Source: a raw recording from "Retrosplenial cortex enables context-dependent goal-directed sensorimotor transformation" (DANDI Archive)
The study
Thirsty head-fixed mice learn to lick for water within 1 s of a brief whisker deflection, but only during one of two background noises, which alternate every 20 trials; licking after a tone is always rewarded. The authors ask how context changes the flow of cortical activity from sensation to movement.

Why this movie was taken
It is one of many sessions, not chosen for what it shows. Awake mouse PB185; widefield fluorescence of left dorsal cortex through the cleared skull; jRGECO1a (line inferred), brighter means more neuronal population calcium; single cells unresolved. One greyscale dF/F panel, -3.3% (black) to +13.8% (white), relative to each pixel's 25th percentile. Blood volume and movement also alter brightness; no haemodynamic correction. Anterior right, lateral up, midline along the bottom; top right corner is outside the brain. Approximate atlas positions (x, y %): whisker S1 (36,42), whisker S2 (34,26), auditory (26,18), tongue/jaw S1 (61,41), tongue/jaw M1 (74,52), anterolateral motor (80,66), whisker M1/M2 (70,81), retrosplenial (43,90). 27.8 µm pixels, enlarged 2x; 0.15 s per frame (15 averaged), 0-29.85 s. Pink noise (whisker unrewarded). Events: 2.9 s whisker, first lick ~3.2 s, no water; 13.2 s no-stimulus trial; 22.2 s and 29.7 s tones; no lick response in these three. Other movements unlisted.

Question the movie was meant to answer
Does cortical brightness change around the whisker, tone and no-stimulus trials or at other times, and where and when?

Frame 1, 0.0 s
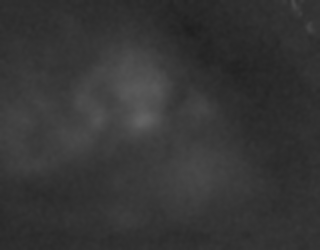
The left dorsal cortex of an awake, thirsty mouse is filmed here as a sheet of interconnected areas, with jRGECO1a reporting the pooled calcium entry that accompanies spiking and synaptic drive in many neurons. From other work, a whisker deflection reaches barrel cortex (whisker S1) through brainstem and thalamus, spreads to whisker S2 and whisker motor cortex within tens of milliseconds, and can then recruit tongue and jaw motor areas and anterolateral motor cortex when the mouse licks. A tone enters through auditory cortex. Pink noise now signals that licking to the whisker will go unrewarded, so the test is whether the same sensory input still reaches the licking network, as against a tone that always pays.

About 2.9 s before the first stimulus, the cortex is quiet but not silent. Most areas sit near their low reference level, while somatosensory cortex around whisker S1 is a few percent above it, with its strongest focus just anteromedial to the atlas point. Tongue/jaw S1 and medial frontal cortex behind whisker motor cortex are faintly raised, and anterolateral motor cortex is near baseline. This patchiness probably reflects spontaneous activity or small whisker or body movements, though blood volume could contribute; one frame cannot separate them.

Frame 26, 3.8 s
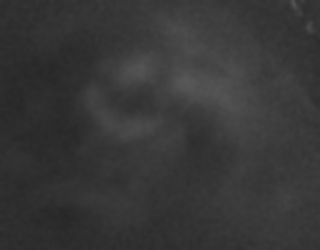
The orofacial sensorimotor cortex is most active just before the whisker deflection and wanes through it and the lick, so this activity is not a consequence of the stimulus. At 0.9 s cortex between whisker S1 and tongue/jaw S1 fires a one-frame burst of about 5% with no listed event; by 1.1 s it has fallen below reference together with tongue/jaw M1 and anterolateral motor cortex. Weak medial and posterior activity follows. Cortex beside whisker S1 rises at 2.3 s and tongue/jaw S1 by 2.4 s, peaking near 4.5% at 2.9 s and reaching tongue/jaw M1. This rise probably reflects mouth, whisker or body movement, or preparation to lick.

In the first frame after the deflection tongue/jaw S1 falls by about 1%. In other work whisker input transiently suppresses this cortex (PMC8285666), but a change this small may be chance. Whisker S1 gains less than 0.5%, and only a small patch near auditory cortex gains about 1.5%; in another session from this mouse two deflections raised whisker S1 by 2.5-4% within 0.3 s. The sensory response is therefore weak or absent here. Orofacial activity keeps declining through the first lick to about half its peak by 3.8 s, while a partial ring surrounds a dimmer core anterior to whisker S1. Unrewarded licking and its feedback may sustain what remains, though movement and blood volume could contribute.

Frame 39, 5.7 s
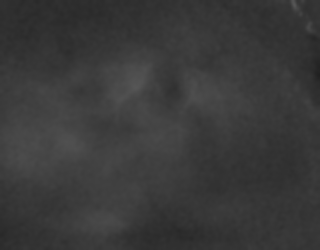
The cortex produces a second, brief burst about 1.2 s after the deflection, too late to be the direct whisker response, and its focus jumps from the whisker side to the mouth side. At 4.1 s calcium activity reaches about 5.5% between whisker S1 and tongue/jaw S1, beside the dim core of 3.8 s. One frame later that focus has gone and tongue/jaw S1, with an arm toward tongue/jaw M1, is strongest at about 4%; by 4.4 s it too has collapsed. A self-generated whisker movement followed by continued licking would fit this order. So fast and local an exchange argues against blood volume or brain movement as the main cause.

By 4.8 s activity has moved medially, from the rim of whisker S1 through the probable limb and trunk somatosensory areas toward retrosplenial cortex, perhaps reflecting a postural adjustment; the sharp dark line through it is probably a vessel. This fades by 5.4 s. At 5.6 s cortex anterolateral to whisker S1 flashes to about 3.5%, perhaps another whisk, and at 5.7 s weak activity appears in posterior cortex, probably visual areas, and near retrosplenial cortex. Anterolateral motor cortex stays low.

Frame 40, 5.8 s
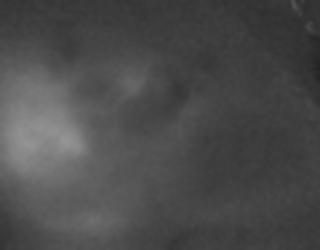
Posterior cortex, probably primary visual cortex and neighbouring higher visual areas, switches on abruptly as a group, with no listed stimulus and 2.9 s after the whisker deflection. Its calcium signal climbs from about 1-2% to roughly 6-7% above reference within one 0.15 s frame. The two strongest foci appear where faint activity was already present at 5.7 s, so that weak signal was probably the start of this event, which grew in place rather than arriving from whisker cortex.

Retrosplenial cortex, which is strongly linked to visual areas in other work, rises more weakly. Whisker S1 barely changes, and tongue/jaw and anterolateral motor cortex stay low, so there is no sign of renewed engagement of the licking network. An eye movement, a change in light or a spontaneous visual-network burst could be responsible. The speed argues against blood volume alone, and the regional confinement makes whole-brain movement less likely.

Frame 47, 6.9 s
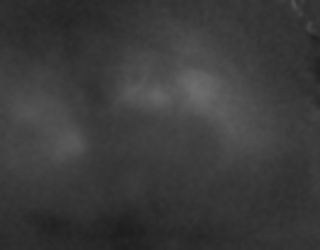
Cortical activity moves from the visual areas to the orofacial sensorimotor network, again without a listed stimulus. Visual cortex holds its burst until 6.0 s, then halves in about 0.4 s and fades to a weak anteromedial remnant. That is close to the 0.39 s half-decay of jRGECO1a measured in mouse visual cortex (PMC4846379), so its neurons could have stopped abruptly. Retrosplenial cortex falls faster, from about 2.5% to 0.6% in one frame at 6.2 s, and is slightly below reference by 6.9 s.

At 6.0 s a strip of probable limb somatosensory cortex rises briefly. Cortex anterolateral to whisker S1 leads orofacial activity at 6.2-6.3 s, then tongue/jaw S1 becomes the strongest focus from 6.5 s and peaks near 5% at 6.6-6.8 s, 3-4% above its 5.8 s level. A weaker arm reaches tongue/jaw M1 and persists at 6.9 s as the focus dims; anterolateral motor cortex stays low.

A body, whisker and then mouth movement, possibly another lick, would explain this order. The visual burst may mark the start of the same spontaneous movement or arousal episode, but areas rise in place, so the sequence does not show that visual cortex drives orofacial cortex.

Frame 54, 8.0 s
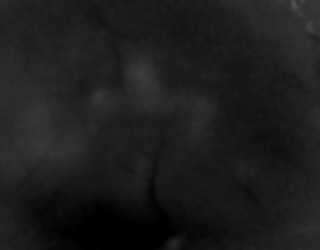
The orofacial network is re-engaged as a separate burst, again with no listed stimulus. Activity first shifts back from tongue/jaw S1 to cortex bordering whisker S1, which peaks at 7.0-7.2 s with a medial extension into probable limb somatosensory cortex. By 7.5 s both have collapsed. Tongue/jaw S1 then jumps about 5% by 7.7 s, its arm reaching tongue/jaw M1, and is mostly gone by 8.0 s, when a weak focus returns near whisker S1. This alternation probably reflects successive whisker, body and mouth movements, perhaps another lick. Posterior visual cortex stays weakly active, easing to reference by the end.

Beneath these bursts, the whole cortex dims by about 2% and sharp dark vessels emerge from 7.2 s. Vessel dilation after the recent activity, with blood absorbing more light, is the likeliest cause: a calcium-insensitive tdTomato mouse shows the same broad dimming with darkening vessels. Retrosplenial cortex falls further, to the display floor (-3.3%), within its own sharp outline and after the vessels have stopped darkening, so its neurons probably also lost activity.

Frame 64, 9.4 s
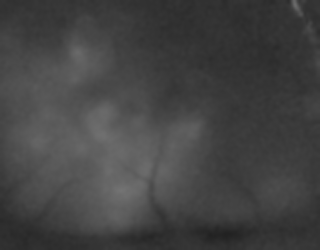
The orofacial sensorimotor network swings through a burst, a deep shared quiet and its strongest burst yet in this run, again with no listed stimulus. Tongue/jaw S1 flashes to about 4% at 8.1 s, and at 8.3 s activity switches to cortex just anterior to whisker S1. By 8.6 s this has collapsed too: orofacial cortex from the whisker S1 border to tongue/jaw M1 lies below the display floor, with anterolateral motor cortex 2.4% below reference. By 8.7 s paired foci near tongue/jaw S1 and a patch between tongue/jaw M1 and anterolateral motor cortex brighten together; by 9.0 s they form a continuous band, peaking near 6% in tongue/jaw S1 and lifting anterolateral motor cortex to 1.5%. Mouth movement or licking, separated by a pause or active suppression, would fit this.

By 9.4 s that band has collapsed and weaker activity spans lateral cortex near auditory cortex, visual cortex, the border of whisker S1, probable limb areas and cortex bordering retrosplenial, suggesting a broader body movement or arousal shift.

Visual cortex drops below the display floor at 8.3 s, within a sharp outline, as retrosplenial cortex partly rebounds. The vessels stay equally dark through this exchange, so local loss and recovery of activity explain it better than blood volume.

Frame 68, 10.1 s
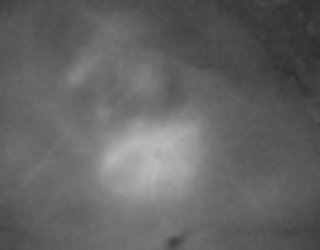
Medial somatosensory cortex, probably the limb and trunk areas, now produces the largest burst so far, with no listed stimulus. At 9.6 s activity has barely changed. By 9.8 s calcium rises along an oblique band medial to whisker S1, and by 10.1 s the band has filled into a sharply bounded territory, up from about 3-4% to 8-9%. A limb or postural movement, with its sensory feedback, would explain this and strengthens my earlier guess of a broader body movement. Filling in place fits recruitment of neighbouring body-part maps better than a wave crossing cortex.

The orofacial network is not leading this time: a patch between whisker S1 and tongue/jaw S1 peaks at 9.9 s and weakens, and anterolateral motor cortex rises only with the general background.

That background climbs about 2% across cortex, while dark vessels fade and one turns faintly bright. Reduced blood volume or brain movement probably contributes, but neither readily explains the far larger confined burst.

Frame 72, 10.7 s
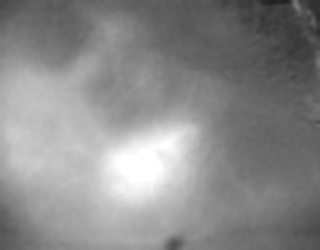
The probable limb and trunk somatosensory areas escalate instead of ending their burst, and posterior cortex joins them, still with no listed stimulus. The limb-trunk territory holds near 9% through 10.4 s, rises at 10.5 s, then passes the display ceiling (13.8%) in its posterior core at 10.7 s, so its true peak is hidden. This two-step rise would fit a sustained or second, stronger body movement, such as a postural push.

Visual cortex and its neighbours climb from about 4% at 10.4 s to nearly 10% at 10.7 s, with retrosplenial cortex also rising, to about 8%. The whole field brightens by about 3% at the same time, and whisker S1, orofacial and anterolateral motor areas gain no more than that, so this is not a licking pattern. Arousal or movement-related input to visual cortex, known from other work, probably contributes.

Bright edges and rough texture at the anterolateral brain margin, sharpest at 10.5 s, suggest tissue displacement, which supports real movement. Blood volume and displacement could supply much of the shared brightening, since a calcium-insensitive tdTomato mouse shows field-wide swings of several percent, but not the confined peaks.

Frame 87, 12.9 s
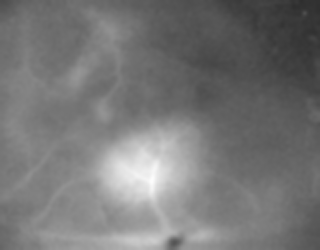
The body-movement episode spreads to the whole dorsal cortex and then leaves the limb and trunk areas firing almost alone. The shared level climbs from 5.5% at 10.7 s to about 8% at 11.3 s; retrosplenial cortex reaches nearly 12%, tongue/jaw S1 8% and anterolateral motor cortex 7%, each its highest so far. Arousal could drive this, but a tdTomato mouse shows field-wide changes of several percent with brightening vessels, so the shared rise cannot be assigned to neurons alone.

Confined activity is safer evidence. At 11.1 s the limb-trunk focus shifts to its anterior end. At 11.3-11.4 s a compact focus in whisker S1 exceeds the display ceiling while a patch near whisker M1/M2 rises to about 10%. With no listed deflection, self-generated whisking or whisker contact is the likeliest cause; the two areas are strongly interconnected in other work, but the direction of flow is unresolved. Both ease to 8-9% by 11.7 s.

The limb-trunk territory, down to about 11%, passes the ceiling again from 12.0 s and is still near 12% at 12.9 s, probably from renewed movement. Visual cortex stays near 9% until 12.5 s, then falls to about 5%. Tongue/jaw and anterolateral motor cortex are back at 3-4%, below the field as a whole, as the no-stimulus trial approaches.

Vessels and the midline sinus brighten further while the marginal texture fades, which points to blood rather than displacement alone.

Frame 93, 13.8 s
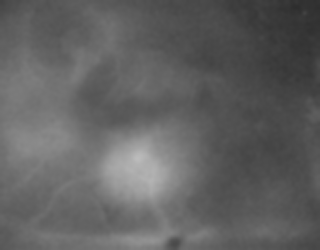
The limb and trunk somatosensory areas wind down, and the no-stimulus trial at 13.2 s evokes no visible change. Their calcium signal eases from about 12% at 12.9 s to 10% at 13.3 s while keeping its outline, as expected if movement-related drive is waning and jRGECO1a decays slowly. At 13.5 s one small focus within the lateral part of the territory rises to about 12-13%, then fades with the rest to about 8% by 13.8 s. That restricted recruitment probably reflects a brief movement or contact of one body part. A single, unrepeated event 0.3 s after the trial marker does not amount to a trial response.

As it fades, posterior cortex, probably lateral visual areas, rises from about 3% to 5-6% by 13.8 s, while the whisker S1 region dims. Tongue/jaw and anterolateral motor cortex stay low, matching the absence of licking. The bright vessels lose about half their contrast between 13.2 and 13.8 s, a gradual fade that suits a blood signal recovering as the movement ends.

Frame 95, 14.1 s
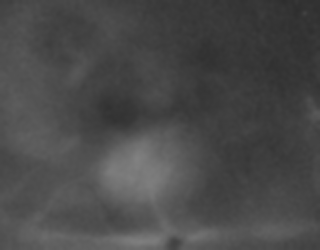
The cortex is returning toward rest together, as the body-movement episode loses its drive. The limb and trunk territory falls from about 8-9% to 5% in 0.3 s, keeping its outline while the small lateral focus blends into it. Lateral visual cortex also drops, from about 5% to 2-3%, so its rise at 13.8 s was brief and did not start another visual burst. A shared decline fits waning movement or arousal, with jRGECO1a decay slowing the visible fall; returning blood volume could add to it.

Whisker S1 dims to near its reference level, and by 14.1 s a compact dark patch stands out at its atlas position. Barrel neurons have probably become less active than their neighbours, perhaps because the whiskers are still, though local inhibition or blood absorption could contribute. Tongue/jaw and anterolateral motor cortex sink slightly too, so 0.9 s after the no-stimulus marker there is still no sign of licking preparation.

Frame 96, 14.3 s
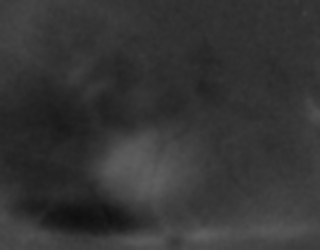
Posterior cortex now falls quiet much faster than the rest. Retrosplenial cortex drops from about 1-2% to roughly 2% below reference in one 0.15 s step, forming a sharply bounded dark territory along the midline, while visual cortex falls about 3% to slightly below reference. The limb and trunk areas ease only from about 5% to 3%, and frontal cortex barely changes.

Retrosplenial and visual neurons probably lost ongoing activity together, perhaps in a brief synchronised pause as arousal wanes; their strong links in other work fit this. The speed argues against blood volume alone, and the confinement to posterior areas against a uniform brightness change, though brain movement remains possible. A fall this steep also shows that jRGECO1a decay is not the only thing setting the pace of decline.

Whisker S1 changes little and no longer stands out as its neighbours darken, so its selective quiet at 14.1 s was short-lived. Licking areas stay low.

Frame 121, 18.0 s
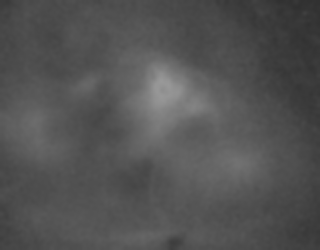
The posterior cortex recovers from its quiet in stages, then the orofacial network and frontal motor cortex re-engage with no listed stimulus. By 14.6-14.8 s visual cortex has fallen below the display floor and the limb and trunk territory has emptied, while retrosplenial cortex dips once more and then partly recovers. The limb-trunk territory re-activates weakly, to about 2%, at 15.2-15.3 s. Visual cortex recovers more slowly, its deficit shrinking to an anterolateral rim at 15.5 s before weak activity returns by 16.1 s, when retrosplenial cortex dips again. The two posterior areas thus went quiet together but recover separately, as local suppression or reduced drive after the movement could explain, with blood absorption perhaps prolonging the dip.

Tongue/jaw S1 rises first, to about 3% at 16.1 and 16.5 s. From 17.3 s cortex between whisker S1 and tongue/jaw S1 reaches about 5-6%, together with a patch at the edge of anterolateral motor cortex at about 3%. Both persist to 18.0 s, when the posterior focus, near 7%, spreads into tongue/jaw S1. Whisking with mouth movement, perhaps spontaneous licking, would fit. The background has also risen about 2%, so arousal or blood volume probably contributes.

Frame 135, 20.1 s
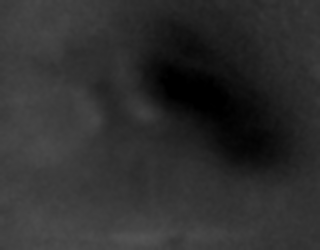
The orofacial sensorimotor network fires again, then falls into a deep, shared quiet. Its 18.0 s burst vanishes for one frame at 18.2 s, then returns stronger: at 18.3-18.5 s cortex between whisker S1 and tongue/jaw S1 reaches about 9%, with a weaker patch bordering anterolateral motor cortex. All have collapsed by 18.8 s, leaving retrosplenial cortex, near 3%, as the brightest area. At 19.1-19.4 s only cortex at the anterior border of whisker S1 re-activates, to 4-5%, perhaps from whisking.

A dip opens in tongue/jaw S1 at 19.7 s, eases at 20.0 s, and by 20.1 s spans tongue/jaw M1 to the border of anterolateral motor cortex, at or below the display floor. Background falls only about 2%, and weak foci survive beside whisker S1. The dip covers connected licking areas, so these neurons probably lost drive together as the mouth stilled, or were actively suppressed; in other work orofacial cortex is transiently suppressed after a whisker stimulus, which helps mice withhold premature licks (PMC8285666), though no listed stimulus occurs here. The vessels do not darken with the dip, and a calcium-insensitive tdTomato mouse shows no local changes of this size, so blood is an unlikely cause.

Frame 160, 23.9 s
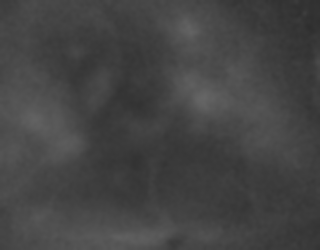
While tongue/jaw cortex stays suppressed, cortex at the anterolateral border of whisker S1 fires without it; the tone then coincides with a brief tongue/jaw rise, but no auditory response or lick. Bursts of about 6% at 20.4 s and 8% at 20.9 s at this border pair with a patch between anterolateral motor cortex and whisker M1/M2 (2.5-3%), while tongue/jaw S1 stays 1-3% below reference. Whisking with the mouth still would fit, and such opposite changes argue against blood. By 21.3 s tongue/jaw S1 has regained about 6%.

At 22.1 s a dip again spans the whisker S1 border to tongue/jaw M1. In the frame beginning at the tone (22.2 s) tongue/jaw M1 jumps by 4%, tongue/jaw S1 and anterolateral motor cortex by nearly 3%. At 22.4-22.5 s activity switches to the whisker S1 border (6.5%) and the frontal patch (4%), and by 22.7 s mostly ends. This could be an incomplete lick preparation started by the tone, but the same pair fired twice without it. Auditory cortex does not rise, and a patch just posterior to it, active since 21.5 s, weakens; a rewarded tone in another session from this mouse raised auditory cortex by over 2% within 0.3 s.

Tongue/jaw S1 reaches about 5% at 23.4 s, perhaps from late mouth movement, and persists weakly at 23.9 s as probable visual cortex brightens.

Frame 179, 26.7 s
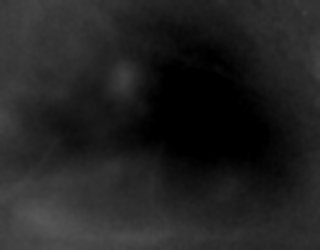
The orofacial-whisker network fires a run of short bursts separated by dips, with no listed stimulus, and then switches into a far broader quiet than at 20.1 s. Cortex between whisker S1 and tongue/jaw S1 reaches about 5% at 24.8 s, with a weaker patch bordering anterolateral motor cortex, and stays active at 24.9 s while tongue/jaw S1 already falls below reference. At 25.2 s it refires and the focus spreads into tongue/jaw S1, peaking near 7.5% at 25.4 s. After another dip at 26.0 s it reaches nearly 7% at 26.1 s, shifts to an oblique band in whisker S1 at 26.3 s as tongue/jaw M1 dims, then lights both sides at once at 26.4 s, again near 7%, from whisker S1 to tongue/jaw S1. Repeated whisker and mouth movements probably explain this, with licking possible.

One frame later the whole band is gone, tongue/jaw S1 having fallen more than 6%, and by 26.7 s tongue/jaw S1 and M1 are below the display floor, with anterolateral motor cortex about 3% below reference. Only a weak focus survives beside whisker S1, and a shallower dip reaches posterior cortex. Such a fall is too fast and local for vessel dilation, and a tdTomato mouse shows nothing comparable; lost drive or active suppression after strong firing is likelier.

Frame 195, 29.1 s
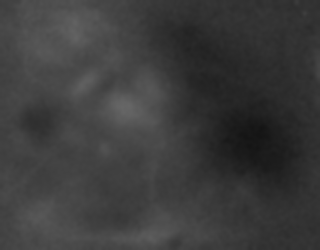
The licking network leaves its deep quiet through two rebounds, then partly withdraws again before the tone. Tongue/jaw S1 is still at the display floor at 26.9 s, but by 27.0 s a band from it to anterolateral motor cortex has risen to 2-3%, a gain of more than 5% in tongue/jaw S1 in one frame. It sinks back at 27.2 s, and at 27.5 s tongue/jaw S1 reaches about 6%, with a weaker extension toward tongue/jaw M1. Cortex at the anterior border of whisker S1 darkens meanwhile and deepens to -3% at 27.8 s, and probable visual cortex, low since 26.7 s, dips again, so this is not a general brightening. A mouth movement, perhaps a lick, with whiskers still could explain the contrast, or competitive inhibition between the face maps.

The burst is gone by 27.8 s, and tongue/jaw S1 manages only about 3% at 28.7-28.8 s. By 29.1 s weak activity favours whisker S1 and lateral cortex near auditory cortex, while cortex between tongue/jaw M1 and anterolateral motor cortex dips about 2% below reference. With the tone still 0.6 s away, the auditory-side rise is spontaneous or movement-related, and lick preparation is not evident.

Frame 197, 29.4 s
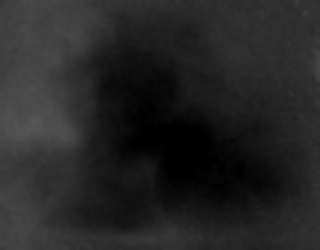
The sensorimotor cortex falls into a broad quiet before the tone, which is still 0.3 s away, so the tone cannot be the cause. At 29.3 s the weak whisker S1 activity gives way to a band reaching tongue/jaw S1, only about 2-3% above reference, while a dip opens medially in probable limb sensorimotor cortex. The earlier tongue/jaw M1 dip partly recovers.

By 29.4 s that band has gone. The medial dip deepens past the display floor and joins falling activity in whisker S1 (down about 3%), whisker M1/M2, tongue/jaw S1 (down nearly 4%), tongue/jaw M1 and anterolateral motor cortex, all now about 2% or more below reference. Lateral visual cortex instead brightens to about 2%, so a uniform loss of light is not the explanation.

Sensorimotor neurons probably lost drive together as body, whiskers and mouth stilled, or were suppressed. The fall is steeper than a jRGECO1a transient ending (half-decay near 0.39 s in other work, PMC4846379), but ongoing calcium may be much larger than these small changes, and a calcium-insensitive tdTomato mouse shows no such local drops. The licking areas are again included, but the medial start and whisker involvement suggest more than the mouth stilling.

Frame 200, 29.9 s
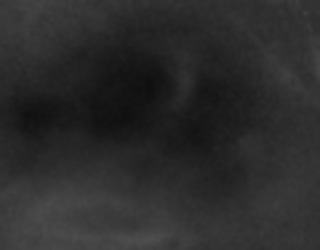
The sensorimotor quiet is broken by one brief, confined burst, and the movie ends before a later tone response can be judged. At 29.6 s cortex between whisker S1 and tongue/jaw S1 rises from below reference to about 4.5%, while both neighbours stay low. A small mouth or whisker movement could recruit such a restricted face territory. It precedes the 29.7 s tone, or at most borders it, so a tone response is unlikely. By 29.7 s it is back near reference. A calcium-insensitive tdTomato mouse shows no flash this local and fast, so brain movement is an unlikely cause.

The medial dip lifts meanwhile, as retrosplenial and medial posterior cortex rise to 1-3% before easing. Lateral visual cortex falls by about 4%, again an exchange between areas, not a uniform change.

In the frame beginning at the tone, tongue/jaw S1 dips by another 2-3%, reaching the display floor beside its atlas position, with tongue/jaw M1 also low. At 29.9 s it has partly recovered, whisker and tongue/jaw S1 remain 1.5-2% below reference, and auditory and anterolateral motor cortex show no rise above it. With at most about 0.3 s of post-tone recording, that does not rule out a later response.

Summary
The dorsal cortex of this awake mouse works as linked sensory and motor maps that are rarely all active together. jRGECO1a reports their pooled calcium activity; field-wide brightness also carries blood and movement. Tongue/jaw S1 rose from 2.4 s, peaked at 2.9 s just before the whisker deflection, and declined through the unrewarded lick. Short orofacial bursts recurred without listed stimuli (0.9, 4.1, 6.6-9.0, 17.3-18.5, 20.4-20.9, 24.8-26.4 and 27.5 s), their focus moving between the whisker S1 border and tongue/jaw S1, probably with whisker and mouth movements. Visual cortex burst alone at 5.8 s. The largest event filled probable limb and trunk cortex from 9.8 s, passed the display ceiling at 10.7 and 12.0 s, accompanied a cortex-wide rise to about 8% at 11.3 s, and waned by 14.1 s; body movement is likeliest. Posterior areas then fell quiet (14.3-14.8 s). Licking areas dipped deeply at 8.6, 20.1, 26.7 and 29.4 s.

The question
Partly answered. Cortical brightness clearly changes, but mostly away from the trials. After the deflection whisker S1 gains under 0.5%, against 2.5-4% in two trials of another session from this mouse, and orofacial activity is already falling. The no-stimulus trial shows no response: only a small limb-area focus at 13.5 s amid an ongoing decline. At the 22.2 s tone tongue/jaw M1 jumps 4%, then the whisker S1 border (6.5%) and a frontal patch (4%) fire by 22.5 s, without auditory activity; similar pairs fired at 20.4 and 20.9 s without a tone, so the link is unproven. The 29.7 s tone has about 0.3 s of recording and no early rise. The largest change (9.8-12.9 s) has no listed cause. One session in one context cannot show a context effect.

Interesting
1. Tongue/jaw S1 and M1 dip together to or below the display floor (8.6, 20.1, 26.7 s), then tongue/jaw S1 rebounds (9.0, 21.3, 27.0-27.5 s); at 20.4-20.9 s the whisker S1 border fires while tongue/jaw S1 stays low. This could be lost drive or active suppression as the mouth stills. A tdTomato mouse shows no such local dips, so calcium is likely; the cause is uncertain. Test: jaw and tongue video, and recordings from inhibitory and excitatory neurons.

2. Probable limb and trunk cortex shows repeated peaks inside a nearly fixed outline (10.1-13.8 s), joined by visual cortex at 10.7 s; a similar territory brightens after rewarded licking in another session from this mouse. This could be body-map feedback plus an arousal signal. Movement is likely, but the shared background and bright vessels resemble changes in the tdTomato mouse, so amplitudes are doubtful. Test: body video, pupil tracking, limb-evoked maps and calcium-independent reflectance.

3. Retrosplenial and visual cortex switch low states separately: retrosplenial dark at 8.0 s, partly rebounding as visual cortex drops at 8.3 s; a shared fall but staggered recovery after 14.3 s. Steady vessels and sharp outlines favour local network states, with moderate confidence. Test: repeat across sessions with motion and blood controls, plus simultaneous electrodes in both areas.

